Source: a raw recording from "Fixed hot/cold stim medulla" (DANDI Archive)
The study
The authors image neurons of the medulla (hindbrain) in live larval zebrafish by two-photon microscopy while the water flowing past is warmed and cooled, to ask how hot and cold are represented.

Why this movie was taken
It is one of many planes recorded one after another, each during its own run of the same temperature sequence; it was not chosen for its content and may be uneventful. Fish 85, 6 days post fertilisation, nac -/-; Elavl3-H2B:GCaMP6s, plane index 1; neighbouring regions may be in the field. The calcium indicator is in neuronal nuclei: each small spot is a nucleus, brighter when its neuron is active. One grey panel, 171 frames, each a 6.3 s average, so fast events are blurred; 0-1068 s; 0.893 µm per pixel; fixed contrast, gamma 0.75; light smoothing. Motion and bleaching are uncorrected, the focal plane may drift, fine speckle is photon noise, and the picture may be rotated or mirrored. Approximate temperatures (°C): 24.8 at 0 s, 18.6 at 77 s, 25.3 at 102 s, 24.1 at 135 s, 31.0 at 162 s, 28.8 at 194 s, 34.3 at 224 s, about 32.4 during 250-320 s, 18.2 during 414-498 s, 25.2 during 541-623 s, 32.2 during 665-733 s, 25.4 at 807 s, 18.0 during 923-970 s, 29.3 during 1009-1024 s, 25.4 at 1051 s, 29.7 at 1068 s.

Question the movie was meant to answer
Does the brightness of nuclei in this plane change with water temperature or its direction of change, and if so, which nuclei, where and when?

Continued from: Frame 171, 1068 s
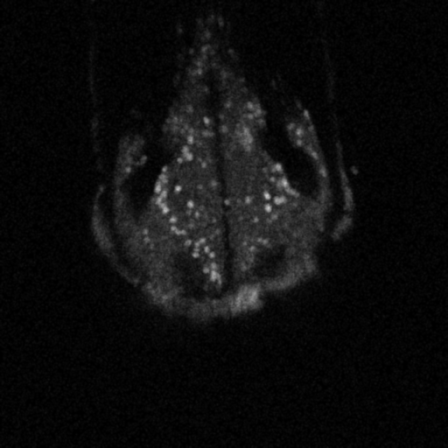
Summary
Hindbrain neurons receive temperature signals relayed from sensory ganglia (known from other work), and nuclear GCaMP6s reports their firing with a slow decay. Paramedian clusters at the wide end, with chains running toward the ears, entered a strong, lasting state in all three cold episodes. A few nuclei of the larger cluster were already bright from 6 s; the cluster filled at 44 s, 383 s and 867-873 s, at about 22-24 °C, stayed on through both 18 °C plateaus, and had shut off again by 94-101, 521 and 993 s. Larvae avoid water below about 24.5 °C [PMC4294643], so this state could serve cool avoidance. In warm or mild water the same clusters fired only in short, weaker bursts (207-220, 239-251, 270, 339, 628-641, 685-716, 741-748 and 773-779 s), some while the tissue held still, which fits an added motor or arousal drive. Ear-side groups were fullest on reaching cold (63-75, 415-427 and about 917-955 s), adapted during the plateaus, and also fired intermittently in heat. The brain slid toward its tapering end after warming and back after cooling, over roughly 15 µm in all; the same coupling appears in other planes of this fish and in another larva, so much of the remaining turnover reflects which cells were sampled.

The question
Yes for some nuclei. The paramedian nuclei at the wide end change with temperature: they are sustained in cold (44-88, 383-509 and 873-980 s) and fall to about a third within 13 s at each rewarming. With the tissue in matched positions, the larger cluster is at least three times brighter at 18 °C than at 30-34 °C, while dim tissue differs by less than a tenth, so neither depth nor a general brightening in cold explains it. Paramedian nuclei in a neighbouring plane of this fish follow a similar sequence. Whether cold acts through sensory input or directly on calcium handling, as in larvae cooled to about 11 °C [PMC8996001], cannot be separated here. The best heat candidate is one nucleus just medial to an ear-side group, active mainly above about 29 °C (207-270, 660-672, 685-722 and 735-748 s), though also at 57-63 s in cold. The best warming-rate candidate is a lateral nucleus beside one ear, active only at 521-534 and 993-999 s; three midline nuclei (986-993 s) and a margin nucleus (82-101 s) are weaker. Cooling-rate candidates are lateral wide-end nuclei at the same spots at 333-371 and 773-792 s, one also at 44-57 s, with little response in the last cooling. The midline-spanning band is brighter near 24-25 °C than at either plateau in matched positions, but this is tentative. Unrecorded swimming and depth shifts limit all of these.

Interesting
The two paramedian clusters differ in onset. The smaller pair gave brief flashes before the second and third cold states (364, 798-810 and 842-854 s), but lasting activity began in the larger cluster first or together with the pair, which filled later or in colder water (half-maximal at 50, 396 and 917 s, against 44, 383 and 873 s), and it fell first or together with the larger cluster. This could mean different cold thresholds on the two sides, or a premotor circuit that settles into a persistent state. I am fairly sure of the order, less of the meaning. Slow temperature ramps with tail recording and unilateral ablation would test it.

Ear-side nuclei and one more medial nucleus on each side fired together at 1018 s, near steady 29 °C, and the medial ones fell by 1024 s. They may share a swim command. I am fairly sure of the burst, because the tissue lay in the same place at 1005 and 1024 s, but unsure of its cause. Faster volumetric imaging with tail recording, or paralysis with fictive swimming, would test it.

One nucleus outside an ear is bright for long stretches in heat, cooling and cold (258-371, 440-490, 754-798, 905-917 and 949-980 s), yet dark at other times with the tissue in the same place. It might follow a slow internal state, perhaps in a cranial ganglion. I am confident that it is one cell and not a cold cell, but not about what drives it. Anatomical registration, ganglion markers and behavioural recording would help.

